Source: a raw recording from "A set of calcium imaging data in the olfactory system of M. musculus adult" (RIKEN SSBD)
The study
In vivo two-photon GCaMP imaging of the adult mouse olfactory system, from sensory neurons to mitral/tufted cells, comparing activity during nasal airflow and during odors at several dilutions. Many recordings are narrow strips scanned at about 28 Hz to follow single sniff cycles.

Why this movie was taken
It is one trial of a concentration series that includes ethyl hexanoate, amyl acetate and blank trials. The mouse is tracheotomized, with artificial sniffing, one cycle per 0.6 s (inferred). Odor: ethyl hexanoate 1:100 (inferred from the file label). GCaMP3 (brighter when calcium rises) is in mitral/tufted cells, probably dendrites in glomeruli (inferred). Both panels show the same 509 x 24 µm strip, 0.66 µm per pixel. Top: fluorescence in gray, fixed contrast, lightly smoothed. Bottom: dF/F against the 48-53 s mean, 4 µm blur, offset not subtracted; black no change, red +30%, yellow +80%, white +150% or more, blue -25%, cyan -50%. 207 frames, 0.106 s apart, each the mean of 3 scans, cover 48.0-69.8 s of a 73 s recording. Odor timing is unrecorded; onset near 55 s is inferred from other sampled trials as well as possibly this one. No breathing trace; no motion or bleaching correction.

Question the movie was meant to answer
Does fluorescence along the strip change around the presumed odor time, and if so where, when, in which direction, and with any sniff-cycle rhythm?

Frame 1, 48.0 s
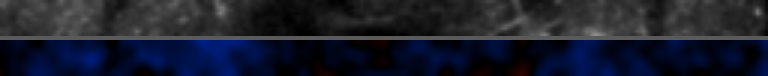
Mitral and tufted cells, the olfactory bulb's output neurons, probably fill this strip with their apical dendritic tufts. Each tuft normally sits in one glomerulus, where axons of sensory neurons sharing one odorant receptor release glamatergic input onto it, while periglomerular and other interneurons shape the response by inhibition. Depolarization and spiking let calcium into the dendrites, and GCaMP3 reports that rise with some lag. The textured neuropil patches, roughly 55-80 µm wide and separated by darker gaps, fit glomeruli, and the thin processes right of the dim middle stretch look like dendrites. Their borders are uncertain in so narrow a strip.

Because the mouse is tracheotomized, airflow through the nose is set by the artificial sniff. From other work, sensory neurons respond to air pressure itself and pass a breathing-locked rhythm to the bulb [PMC8007577], so these glomeruli may pulse every 0.6 s before any odor. Ethyl hexanoate should then excite some glomeruli and perhaps suppress others.

This is the presumed pre-odor state. Calcium sits about 3-7% below the 48-53 s mean in the neuropil patches, most clearly in the left ones, while the dim middle stays near baseline. That could be the trough of an airflow-locked cycle, but slight movement or slow drift could also produce it, and one frame cannot show rhythm.

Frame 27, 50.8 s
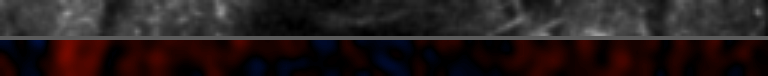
The tufts are already pulsing with the artificial sniff, before the presumed odor. Calcium in every glomerular patch rises and falls once per cycle: the second patch peaks at 48.2, 48.9, 49.5, 50.1 and 50.8 s, swinging about 5-8% either side of its mean, with no sustained response. So steady a 0.6 s pace argues against slow drift or random spontaneous bursts. Clean airflow probably drives the sensory axons mechanically each cycle, and shared receptor input would keep sister tufts together.

The glomeruli do not pulse in unison. The dim middle tends to peak up to 0.1 s before the second patch, and the patch just right of the oblique dendrites up to 0.1 s after it, reaching only about +8-9% at 48.3-48.4 and 48.95 s. In the latest cycle the leftmost patch's inner side is highest, at about +13%. Different mechanical sensitivity or different inhibition could set these phases. Tissue moving with the pump could add to the pulse, but sideways displacement at the sniff pace is below 0.1 µm; small focus shifts remain possible.

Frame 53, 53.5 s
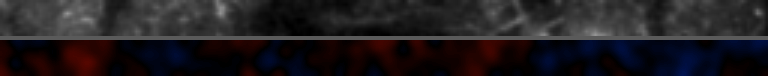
The mitral/tufted tufts keep pulsing with the sniff, and no glomerular patch holds a rise, as expected before the presumed odor. The second patch peaks at 51.3, 51.9, 52.4 and 53.1 s at about +6-10% and drops to about -5 to -9% between peaks; the other patches share the cycle. The strip-wide falls near 51.5, 52.1 and 52.8 s are the regular troughs between sniffs, when calcium clears before the next input, and none needs a separate movement or inhibition to explain it.

The glomeruli keep their order within the cycle. The dim middle peaks up to 0.1 s before the second patch, while the patch right of the oblique dendrites is late and weak, near -6% in its troughs at 51.1, 51.6 and 52.2 s and +8% at its best at 53.2 s. A spread of phases is hard to get from one uniform focus shift, so it favours real differences in airflow drive or inhibition, though tilting tissue could mimic it. The leftmost patch's inner border is high again at the end because its own pulse is rising there.

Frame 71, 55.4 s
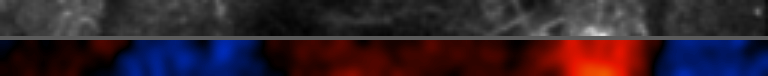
The mitral/tufted tufts of one probable glomerulus, the patch just right of the oblique dendrites, have abruptly switched on, at about the presumed odor onset. Until 55.2 s the whole strip went on pulsing with the sniff, and this patch was in a trough about 7% below baseline. By 55.4 s its GCaMP3 signal averages about +27%, up to nearly +40% in places, stopping sharply at the dark gap to its right. Its neuropil brightens while neighbouring structures stay in place, so movement is an unlikely cause. Sensory axons carrying one receptor type probably released a burst of glutamate onto these tufts in the first odor-laden sniff, since the rise took about 0.2 s, less than one cycle. In the blank trial of the same series this patch shows no such rise, which supports an odor response.

The second and far-right patches do the opposite: they enter the usual trough but miss the upstroke due at 55.3-55.4 s, staying about 10% down. This fits lateral inhibition through periglomerular or short-axon cells, or loss of airflow drive, though one missed pulse cannot yet establish lasting suppression. The leftmost patch still pulses, and the dim middle rises to about +7%, slightly beyond its earlier peaks.

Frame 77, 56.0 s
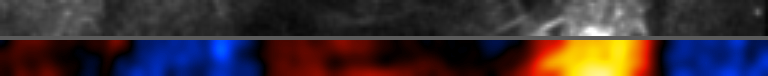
The tufts of the responding glomerulus are now following successive odor-laden sniffs. Their calcium peaks near +29% at 55.5 s, sags to about +16% by 55.7 s, then climbs to about +75% by 56.0 s. The two highs are about 0.5-0.6 s apart, the pace at which the whole strip pulsed before the odor, so each sniff probably delivers its own burst of sensory input. The second pulse is larger probably because it starts on calcium not yet cleared and more odor has reached the epithelium; GCaMP3's nonlinearity may exaggerate it. The short oblique process touching the patch brightens too, while the more distant one barely changes, so the former may be a dendrite feeding this tuft.

The second and far-right patches settle about 12-15% below baseline and stop pulsing, even while the active patch sags and rebounds. Losing their airflow pulse while the leftmost patch keeps a weak one strengthens the case for real suppression, by inhibition or lost sensory drive, since tissue motion would not stop in two glomeruli alone. The thin strand in the second patch, which pulsed most before the odor, now dims most, to about -22%.

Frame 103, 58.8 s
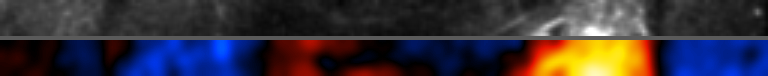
The responding glomerulus is excited anew by every odor-laden sniff, with no clear adaptation more than 3 s after onset. Its tufts never approach baseline: peaks grow from about +107% at 56.6 s to +119-123% at 57.2, 57.7 and 58.4 s, and each is followed by a trough, +67% at 56.9 s and about +75% thereafter. The peaks come 0.6 s apart, the artificial sniff cycle. Calcium outlasts each cycle, through slow clearance, indicator decay or continued firing, so the sniff pulses ride on a plateau, each rising and falling by about 40-50 points.

The second and far-right patches remain about 13-17% down and have almost lost their own airflow pulse, which falls from about 5-7% amplitude before the odor to about 1% or less. In the blank trial of the series the second patch keeps its full pulse and does not dim. This favours real suppression over movement, by GABA-releasing short-axon cells that inhibit output neurons of neighbouring glomeruli [PMC7304284], other interneurons, or reduced sensory drive. The far-right patch also dims in the blank, by about half as much, so part of its fall may not be odor-specific. The leftmost patch hovers just above baseline and still pulses weakly, as does the area around the distant oblique dendrites.

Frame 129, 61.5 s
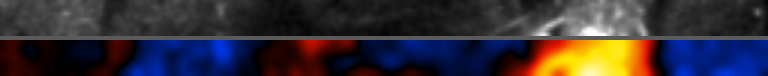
The responding glomerulus is still being driven by every sniff more than 6 s after the response began. Calcium in its tufts peaks at 59.0, 59.6, 60.2, 60.8 and 61.3 s, each about 0.6 s after the last, so its waxing and waning is the sniff rhythm itself. Peaks hold near +109-113% and then reach only +97% in the latest cycle, while troughs have eased from about +75% to +59-68%. That slight decline fits mild adaptation of the sensory neurons or growing inhibition, or the last pulse may carry less odor.

The leftmost patch pulses in the same cycle, to about +5-7% at 59.6, 60.2, 60.8 and 61.3 s, with little other response, as expected if airflow still reaches its axons. The second and far-right patches remain about 13-17% down and nearly flat. In the second patch, a small upstroke to about -9% at 61.3-61.4 s is the largest pulse since the odor began, a possible first sign of weaker suppression.

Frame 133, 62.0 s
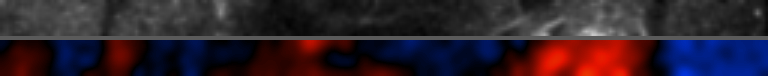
The responding glomerulus is losing its excitation. Calcium in its tufts falls at every step, from about +78% to about +23% by 62.0 s, the lowest level since the second odor pulse. The decline is smooth and patch-wide, and the oblique process beside it stays in place, so movement is unlikely. The upstroke due near 61.7-61.9 s does not come, so the tufts have missed a sniff and this is no ordinary trough. Losing over half the signal in about 0.4 s is roughly what calcium clearance plus GCaMP3 decay would give once glutamate release from the sensory axons drops sharply. Odor offset is the likeliest cause.

The second patch takes the upstroke that the active tufts miss, climbing from about -13% at 61.8 s to -2% by 62.0 s, including its thin strand. Its airflow pulse is returning as its neighbour quiets, which fits release from inhibition or renewed sensory drive. The far-right patch rises only slightly and stays about 13% down, so its suppression may have a different source or slower recovery.

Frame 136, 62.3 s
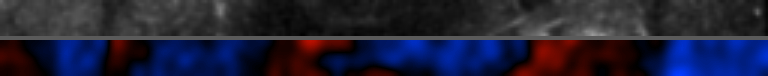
The responding glomerulus has almost returned to rest, which strengthens the case that its odor drive has ended. Calcium in its tufts keeps falling without a rebound, from about +23% to about +4% across the patch, while the side bordering the oblique process stays at roughly +15-20%. The decline since 61.4 s has now outlasted one 0.6 s cycle, so a trough between sniffs can no longer explain it. The sensory axons have probably stopped their strong release, leaving the tufts to clear calcium as GCaMP3 decays. The lagging side could hold slower-clearing dendrites.

The second patch crests near -1% at 62.1 s and slips to about -7%, with the leftmost patch and the dim middle dipping together. This shared fall is the usual trough after a sniff, so the second patch has probably resumed its airflow pulse from a level still below rest. The far-right patch stays about 15% down, so its suppression outlasts its neighbour's excitation.

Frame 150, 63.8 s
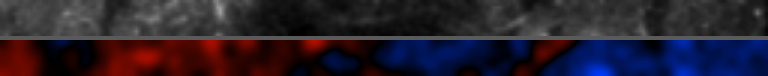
The formerly excited glomerulus has passed through rest into a mild undershoot, while the second patch has left its suppression. GCaMP3 in the active tufts reaches baseline by 62.4 s, then sits about 10-12% below it from 62.8 s, except along a band by the oblique process. Its pulse has nearly gone, although other patches still follow each sniff. With no rebound over more than two cycles, the odor drive has very probably ended. Afterhyperpolarization, lingering inhibition or adapted sensory axons could produce an undershoot that also blunts airflow input. The same undershoot follows ethyl hexanoate at 1:300 and 1:2700 but not the blank, so drift or bleaching alone is an unlikely cause.

The second patch pulses every 0.6 s again, peaking at about +8% at 62.6 s, +12% at 63.2 s and +13% as this interval ends, each peak a little higher. Its tufts are again following clean-air sniffs, perhaps with post-inhibitory rebound. The far-right patch regains only small pulses on a level still about 10-15% down. Bright spots in the second patch gain contrast with each pulse, as active dendrites against a dimmer background would, though a small focus change could add to it.

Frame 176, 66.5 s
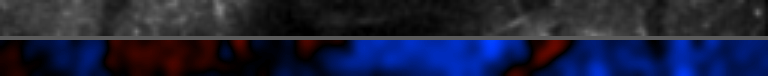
The odor response has not returned. The formerly driven glomerulus stays roughly 8-14% below rest and hardly pulses, while the tufts in the second patch pulse with every clean-air sniff. GCaMP3 there peaks at 63.9, 64.4, 65.0, 65.7 and 66.2 s, rising from about +14% to +18%, with troughs creeping from about +2% to +4%. Both therefore sit above the pre-odor level, as post-inhibitory rebound could produce, though slow displacement of about 0.5 µm in this part of the strip could contribute. The leftmost patch and dim middle pulse in the same cycle.

The far-right patch is recovering: its pulses return and their peaks climb from about -9% to -5%. The dim middle instead drifts down, most beside the oblique dendrites, to about -17% at 66.5 s. That stretch responded little to the odor, so slow drift or a weaker resting drive is more likely there than afterhyperpolarization. The band beside the oblique process fades to about +8% by 64.7 s and then rises again to about +12%. A slight displacement or a lasting change in these dendrites would fit that better than calcium clearance alone.

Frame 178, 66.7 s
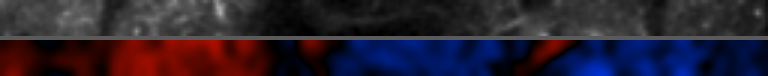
The mitral/tufted tufts in the second patch are rising again, in step with one more clean-air sniff. GCaMP3 there climbs from about +4% to +15% in 0.2 s, with most of the gain in the last 0.1 s. The rise follows the last trough by the usual 0.6 s and matches the size of the preceding pulses, so it continues the series that began as suppression lifted. Airflow is probably driving the sensory axons mechanically.

The leftmost patch moves from slightly below baseline to slightly above, the dim middle recovers by several percent, and the far-right patch climbs from about -12% to -7%, so most glomeruli in the strip share the cycle. Thin processes in the middle and the small spot in the second patch become clearer at the same time, so a pump-linked focus shift may add to the rise.

The formerly driven glomerulus stays about 10% below rest and barely joins in, so there is no renewed odor response. Its tufts, or the axons feeding them, still seem less responsive to airflow than before the odor.

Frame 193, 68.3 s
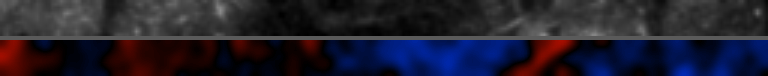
The second patch's mitral/tufted tufts pulse at the pace of the artificial sniff, with no renewed odor response. Their GCaMP3 signal peaks near +22% at 66.8 s, falls to about +5% by 67.15 s, peaks near +20% at 67.4-67.5 s, drops to about +4% at 67.8 s, returns to +18% at 68.0 s and falls to +3% by 68.3 s. Peaks and troughs each recur every 0.6 s, like the pulses before the odor, so clean airflow probably drives the sensory axons mechanically.

The leftmost patch, dim middle and far-right patch share the cycle. The far-right patch reaches baseline at 68.1 s before slipping back, so its sniff responses are approaching their earlier strength. The leftmost patch's pulses grow, to about +15% at 68.0 s. Because fine processes become clearer at the highs, a pump-linked focus shift may supply part of the shared swing. The formerly driven glomerulus eases from about -10% toward -4% with only small pulses, so its undershoot is slowly lifting.

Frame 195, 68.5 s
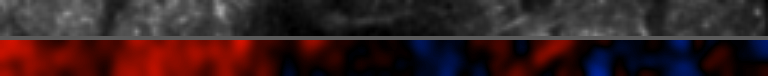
The second patch's mitral/tufted tufts start another sniff-paced upstroke, and there is still no odor-like response. Their GCaMP3 signal creeps from about +3% to +7% by 68.4 s, then jumps to +18% by 68.5 s, a slow-then-fast rise that fits a new burst of sensory input as clean air enters the nose. The previous upstroke began about 0.5-0.6 s earlier, one artificial sniff, but this peak is not yet seen.

The rise is shared by several glomeruli, in a sequence. The leftmost patch and the dim middle gain first, the middle recovering from about 12% down to 3% down beside the oblique dendrites, while the far-right patch is still about 7% down at 68.4 s and reaches baseline only by 68.5 s. The formerly driven glomerulus recovers from about -5% to -2%. The curved process in the middle becomes clearer, so a pump-linked focus shift may contribute. The staggered timing could mean different airflow sensitivity or inhibition, or tissue tilting through focus.

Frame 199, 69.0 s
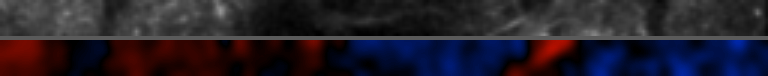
The second patch's mitral/tufted tufts complete another sniff-paced pulse. Their GCaMP3 signal peaks near +22% at 68.6 s, eases at 68.7 s, and drops to about +5% by 68.9-69.0 s. The peak comes 0.6 s after the one at 68.0 s, again the artificial sniff cycle, probably clean airflow driving the sensory axons, although its phase within the sniff is unknown.

The dim middle reaches its high at 68.5-68.6 s and has already begun to fall at 68.7 s, while the second patch is still near its peak; by 68.9-69.0 s the part beside the oblique dendrites is about 7-10% down. This small lead is like that seen before the odor, and it is hard to explain by one uniform focus shift, so part of the pulse is probably real calcium. Small bright structures in the second patch are clearest at the peak and fade as it falls, as active dendrites would, though movement could enlarge the drop. The far-right patch dips together with the second, from about baseline to -8%. The formerly driven glomerulus touches baseline at the peak but shows no renewed odor response.

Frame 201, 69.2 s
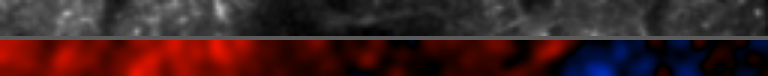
The second patch's mitral/tufted tufts begin the next sniff-paced upstroke, again without any odor-like response. Their GCaMP3 signal climbs from about +5% through +11% to +21% within 0.2 s, and the rise starts about 0.6 s after the previous one did. Clean airflow probably drives the sensory axons mechanically. A mouse heart beats several times faster than this, so the pulse is unlikely to be cardiac, but pump-linked motion could share the pace.

The leftmost patch rises alongside to about +16%, and the dim middle climbs to about +5%, including the stretch beside the oblique dendrites that was about 7% down. Bright spots in both left patches become clearer as they rise, so a focus shift may contribute. The far-right patch joins late, nearing baseline only at 69.2 s, while the formerly driven glomerulus stays about 6% down and does not pulse. That staggered, uneven recruitment fits glomeruli with different airflow sensitivity, and probably some lasting loss of responsiveness in the odor-driven one; tissue tilting through focus could produce part of it.

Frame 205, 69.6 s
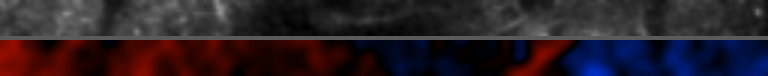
The second patch's mitral/tufted tufts complete another sniff-paced pulse, with no renewed odor response. Their GCaMP3 signal peaks near +23% at 69.3 s, falls to about +17% at 69.4 s, then to about +9-10% by 69.5-69.6 s. The peak follows the last by 0.6 s, matching the artificial sniff, so clean airflow probably drives sensory input each cycle, though pump-linked motion could keep the same pace.

The dim middle again leads: it stops rising and starts slipping at 69.3 s while the second patch still climbs, and its part beside the oblique dendrites is about 5-7% down by 69.4-69.5 s. This repeated lead argues against one uniform focus shift, but not against tissue tilting. Small spots in the second patch are clearest at the peak and fade by 69.5 s, so movement may add to the pulse.

The far-right patch reaches about +2% at 69.3 s, then slips to about -6%, while the formerly driven glomerulus stays about 6-9% below rest and barely pulses.

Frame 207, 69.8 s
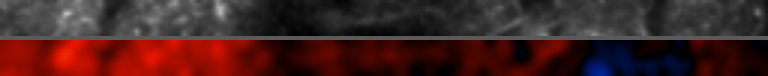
The left glomeruli begin one more sniff-paced upstroke as the movie ends, still without a renewed odor response. GCaMP3 in the second patch's mitral/tufted tufts climbs from about +9% to +23% in 0.2 s, starting roughly 0.6 s after the previous upstroke. That regularity favours airflow-driven sensory input, although pump-linked motion remains possible.

The leftmost patch now rises just as strongly, most near its inner border, reaching about +25-30%. Bright spots there and in the second patch also become clearer, so focus may add to the rise. The dim middle gains most by 69.7 s and then levels off while the left patches keep rising, again hinting that it leads.

The far-right patch returns to slightly above baseline, so its earlier deficit now looks reversible rather than fixed. The formerly driven glomerulus recovers only to about -3%, with some neuropil lower and its oblique band little changed. Slight displacement or a lasting change in those dendrites could explain the band, and the recording ends before this pulse's peak can be confirmed.

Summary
Sensory axons sharing one odorant receptor excite mitral/tufted tufts in a glomerulus, while interneurons can inhibit neighbouring glomeruli; GCaMP3 reports the resulting dendritic calcium with a lag. From 48.0 to 55.2 s the tufts pulsed every 0.6 s around rest, probably with clean airflow. By 55.4 s one probable glomerulus, just right of the oblique dendrites, had switched on. Its calcium rose with each sniff, to +75% at 56.0 s and about +120% by 57.2-58.4 s, with troughs of about +60-75%, until the last pulse at 61.3 s; adaptation was slight. The second and far-right patches fell by about 13-17% and almost stopped pulsing, probably through inhibition or lost sensory drive. The active tufts then quieted, nearing rest by 62.3 s, probably because odor drive ended, and stayed about 10% below rest with little airflow pulse. The second patch resumed pulsing at about 62 s and rose above its pre-odor level, while the far-right deficit largely reversed by 69.8 s.

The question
Largely answered. One patch rises between 55.2 and 55.4 s and falls after 61.4 s. The second and far-right patches darken over the same period. The active patch also responds at 1:300 and 1:2700, to a similar height, but not in the blank or with amyl acetate 1:2700, so an ethyl hexanoate response is well supported, though odor timing is unrecorded. The blank is not silent: at about 55.2 s its leftmost patch and dim middle jump, and its far-right patch dips by about 6-8%, so something in the delivery itself reaches the nose then and part of the far-right fall may not be odor-specific. Sniff rhythm is clear at 0.60 s before, during and after the odor; the active patch swings about 40-50 points per cycle. Motion probably contributes little in the second and far-right patches, whose pulses nearly vanish during the odor yet persist in the blank. Without a breathing trace the phase within the sniff is unknown, and small focus effects remain possible elsewhere.

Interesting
1. Suppression silences the airflow rhythm itself. The second patch's pulse drops from about 7% to 1% and the far-right's from about 5% to under 1%, then both return. Inhibition may gate airflow input, or odor may remove that drive at the nose. Confidence in the loss is high, in its cause low. Test: image sensory axon calcium in the same glomeruli, and block GABA receptors locally.

2. After the odor, the excited glomerulus undershoots and nearly loses its airflow pulse, while the second patch rebounds above rest. The undershoot recurs at 1:300 and 1:2700 but not in the blank; the rebound appears at 1:100 and 1:300, not at 1:2700. Afterhyperpolarization, lingering inhibition or adapted axons could explain the first, release from inhibition the second. Confidence is moderate. Test: record membrane potential, and add a calcium-insensitive red marker to exclude drift.

3. Glomeruli keep different phases. The dim middle leads the second patch by about 0.05-0.1 s, also in the blank, and the active patch pulses roughly 0.1 s earlier in the cycle during odor than before it. Other work reports odor-evoked phase advance in mitral cells [PMC7378796]. Confidence is moderate, since pulse size and indicator kinetics can shift peaks. Test: average unbinned 28 Hz scans by recorded airflow phase.

